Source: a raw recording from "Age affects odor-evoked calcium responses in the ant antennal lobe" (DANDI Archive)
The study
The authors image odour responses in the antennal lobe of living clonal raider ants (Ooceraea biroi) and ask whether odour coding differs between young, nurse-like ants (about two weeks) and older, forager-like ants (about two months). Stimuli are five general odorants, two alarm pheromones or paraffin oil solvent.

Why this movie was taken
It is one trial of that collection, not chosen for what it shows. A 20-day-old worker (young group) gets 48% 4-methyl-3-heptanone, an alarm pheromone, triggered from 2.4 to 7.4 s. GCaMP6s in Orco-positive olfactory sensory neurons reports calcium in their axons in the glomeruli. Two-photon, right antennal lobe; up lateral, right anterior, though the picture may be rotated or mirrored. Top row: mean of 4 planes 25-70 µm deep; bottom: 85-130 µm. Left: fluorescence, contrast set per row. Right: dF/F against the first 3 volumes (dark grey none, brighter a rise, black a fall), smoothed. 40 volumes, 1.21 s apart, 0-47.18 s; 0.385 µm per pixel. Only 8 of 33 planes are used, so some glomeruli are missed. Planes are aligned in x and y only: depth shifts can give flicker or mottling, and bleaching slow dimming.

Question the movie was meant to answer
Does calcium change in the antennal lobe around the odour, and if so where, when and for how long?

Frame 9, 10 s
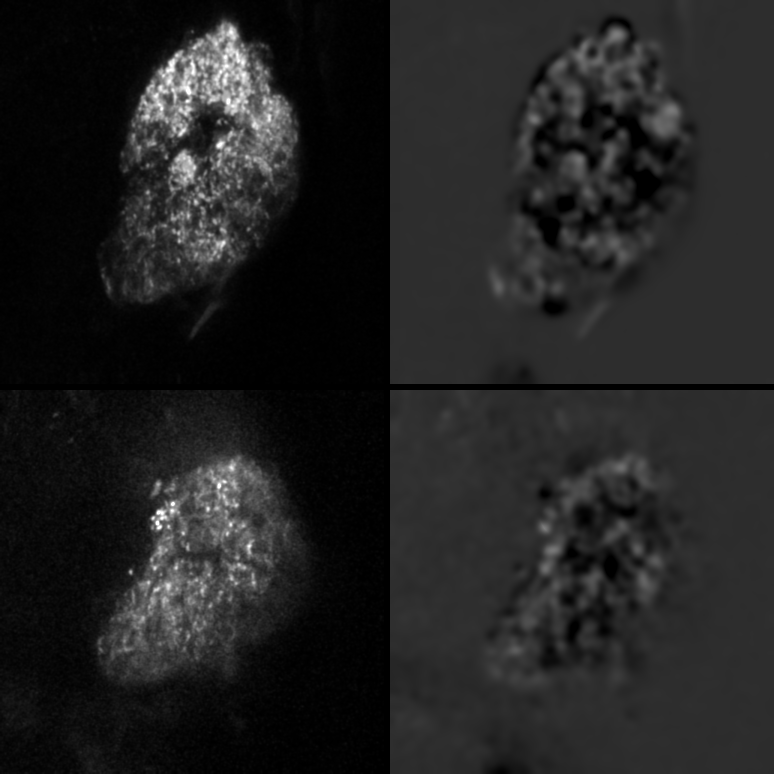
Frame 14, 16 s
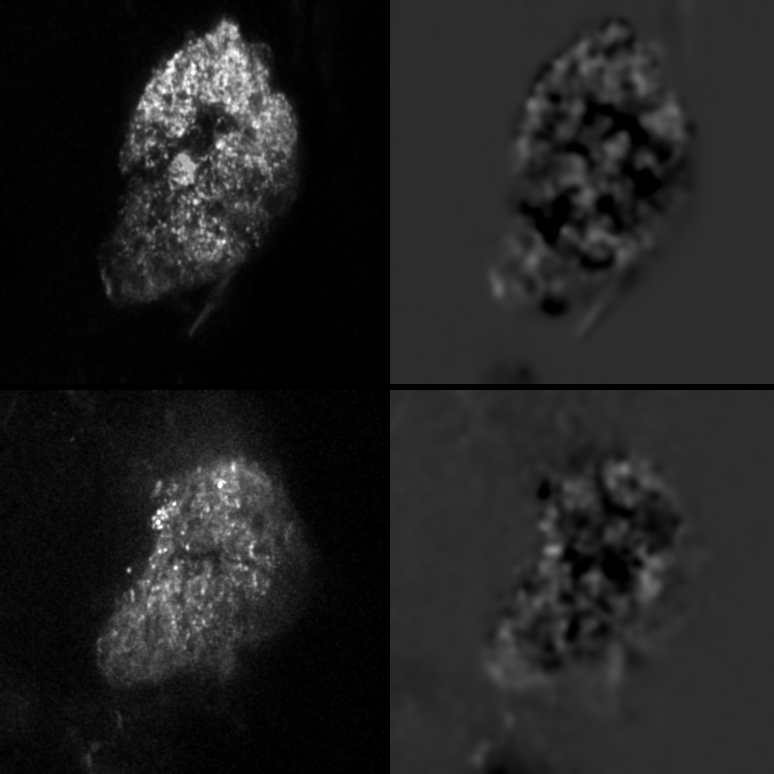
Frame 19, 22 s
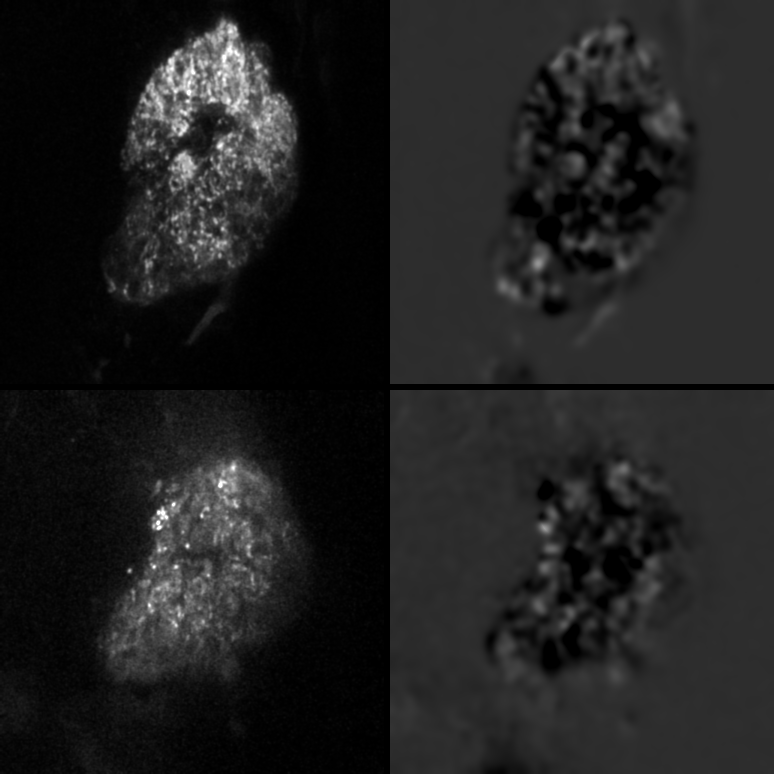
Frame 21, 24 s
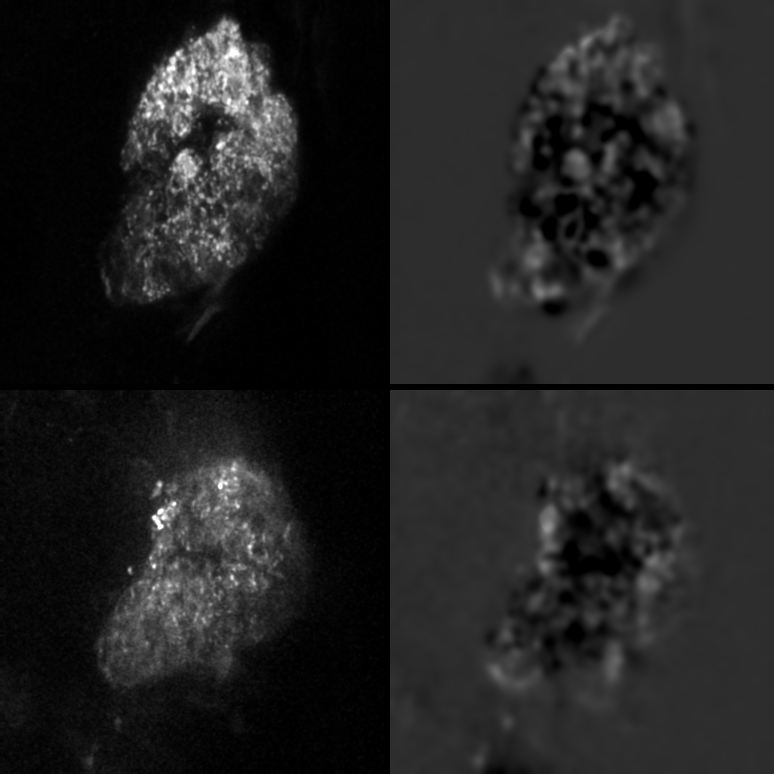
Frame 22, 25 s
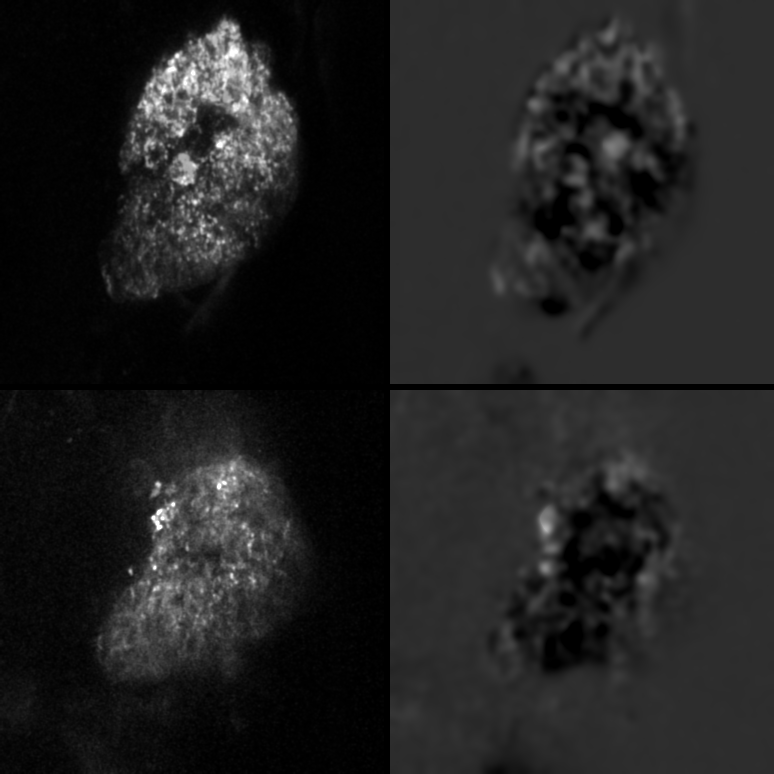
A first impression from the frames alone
Slow input that starts late and long outlasts the alarm-pheromone trigger. Seen: the band brightens from about 8 s, holds at up to about twice rest from 10 to 21 s, then fades over the next 20-30 s while the rest of the lobe stays flat or dims. A second trial of this odour in this ant, noted earlier, has a similar band at nearly the same time without the opening displacement. Established: GCaMP6s decay after brief activity is generally a matter of seconds or less, so it alone would not give a tail this long. Inference: odour may linger, receptors may deactivate slowly, or the axons may keep firing. A prolonged input confined to one probable glomerulus would suit an alarm state that outlasts its cue. The band is thin and at the lobe's edge, so slow depth drift remains the main rival.

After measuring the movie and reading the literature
Alarm scent leaves a slow, lasting nerve signal
In all three young ants given this alarm scent, a small patch at one edge of the brain's smell centre brightened a few seconds after the trigger and took about half a minute to fade, but some other patches were as slow, and scent lingering at the antenna may explain it.

When this young ant was given the alarm pheromone 4-methyl-3-heptanone, a thin strip of sensory axon terminals at the posterior-medial edge of its antennal lobe brightened and stayed bright. It passes noise at 7.3 s, is mostly 2.1-2.45 times rest from 9.7 to 20.6 s, and falls to half at about 28-33 s depending on the box. Tissue just inside stays near rest.

The tests that would settle the cause could not be run: no solvent trial, no odour measurement at the antenna, only 8 of 33 planes. The display averages four planes and aligns them sideways only, so the patch's shape and depth are uncertain.

A similar edge rise appears in 4 of 4 trials of this odour, in 3 of 3 young ants; that it is one glomerulus is inferred from position. The second trial of this ant has no opening lurch. Slow drift is unlikely to be the whole story: before the odour acts, frame 2 shows the peak epoch's upper-lobe texture (r=0.91) with the band at 1.01. Against this, local texture matches less well, and one texture component tracks the band at 0.53 and 0.69. The rim scan favours this site, but masks were small in ants B and C and some interior pixels match too. One older ant given isopropanol lacks it, a weak control.

The late start is mostly ordinary. 3-hexanone drives this site to half by 7.3 s, and the Methods describe a 3 s delay with the peak at frames 9-14. In two trials the patch lags other responders by about one volume.

The tail is real but not special to this patch. Of 18 other responders, 16 fall sooner, but one in A1 outlasts it and one in A2 ties. It is slowest outright in 2 of 4 trials, and after correcting for lobe dimming in none. A shared tail points first to lingering odour, expected of a less volatile ketone (inference). Sensor decay alone is unlikely: the same voxels fall sooner with 3-hexanone, in one trial where neighbours may mix in. Slow receptor deactivation or continued firing stays possible; a link to an alarm state is untested, with no behaviour recorded.

The nearest paper is the source, PMC11265976. Captions say it plots alarm-odour time series for six glomeruli, and this may be one; its text comments on slow decay only for 3-hexanone in old ants' PG_b. Prolonged post-odour calcium is known in fly sensory axons. What may be new is only the written timing in three ants. The decisive test is photoionisation of both ketones at the antenna, with solvent and 3% trials, in all planes.

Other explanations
1. Slow receptor deactivation or continued axon firing after the odour has gone (about 20%). For: in ant B the edge peaks at 23.0 s, another glomerulus at 9.7 s, half-fall 35.1 against 33.9 s (31.5 s with another box); in C the edge falls at 35.1 s, two others at 24.2 and 31.5 s. Against: slow tails are shared; receptors differing in sensitivity would read one lingering odour differently.
2. Depth drift at a bright rim (about 7%). For: x-y alignment only; texture component 2 correlates with the band at r=0.53 (A1) and 0.69 (A2); the local texture match is moderate. Against: best-matched frames still differ about twofold in A1 and 1.4- to 1.8-fold in A2, and timing repeats in three ants. Two depth blocks agree weakly (r=0.29, 0.38): inconclusive.
3. GCaMP6s or calcium-clearance kinetics alone (about 8%): opposed by faster 3-hexanone decay at the site, one trial.
4. Mechanical or airflow artefact (about 5%): not the opening lurch, since A2 lacks it; airflow itself is untested without solvent.
5. Bleaching has the wrong sign for the rise, but makes raw half-falls too short; normalising lengthens several.
6. Projection: 4-plane averages at 15 um spacing, x-y alignment and smoothing could mix neighbours or trade depth for brightness. They could blur the patch's shape, depth and identity; they are unlikely to create the same timing in 4 of 4 trials.

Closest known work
PMC11265976 (opened, source) is nearest: same recordings, odour and glomerular calcium; it plots time series, but comments in text on slow decay only for 3-hexanone in PG_b with age. Left as new: the written timing of a tail lasting tens of seconds to 4-methyl-3-heptanone at an edge patch in three young ants; it may already be visible in Figure 3.
PMC5960692 (opened, passages): fly sensory axons show 'prolonged' glomerular responses after a 10 s odour with pulses checked by photoionisation; same kind of event, but flies and general odorants, and no odour identity in the axons' post-odour pattern.
PMC6581506 (opened, passages): fly axon-terminal calcium is sustained while odour is present; differs, as the odour is still on.
PMC9028461 (opened, passages): review; loss of some odorant-binding proteins or a degrading enzyme prolongs responses; a mechanism lead only.
PMC9941220 (opened, passages): identifies this alarm pheromone and scores behaviour over 10 minutes; no neural data.
PMC3414785 (not opened, abstract only): an esterase shapes pheromone response dynamics in flies.
The authors' 2023 imaging study (reference 18) was not found by search and was not checked.

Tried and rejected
A uniquely slow edge channel: tested over all responders and dropped. 
The A2 comparison spot at (249,235) in a check crosses half at 20.6 s but stays at about 1.4-1.5 later, so it is not evidence. Raw one-frame crossings are fooled by jitter (A2: 20.6 s in checks, 36.3 s with the stricter rule). 
The depth-block test was uninformative. 
The rim scan is weaker than it first looked: rim masks contain only 53 pixels in B and 213 in C, against more than 9,000 in A1 and A2; interior pixels also match the profile (0.14% in A2, 1.6% in B, 0.14% in C, none in A1). One A2 rim pixel matched elsewhere. 
Lobe-normalised 3-hexanone decay is unreliable in the deep planes because the lobe itself responds. 
Literature searches found no odour-clearance or prolonged-response report for this ant and odour.

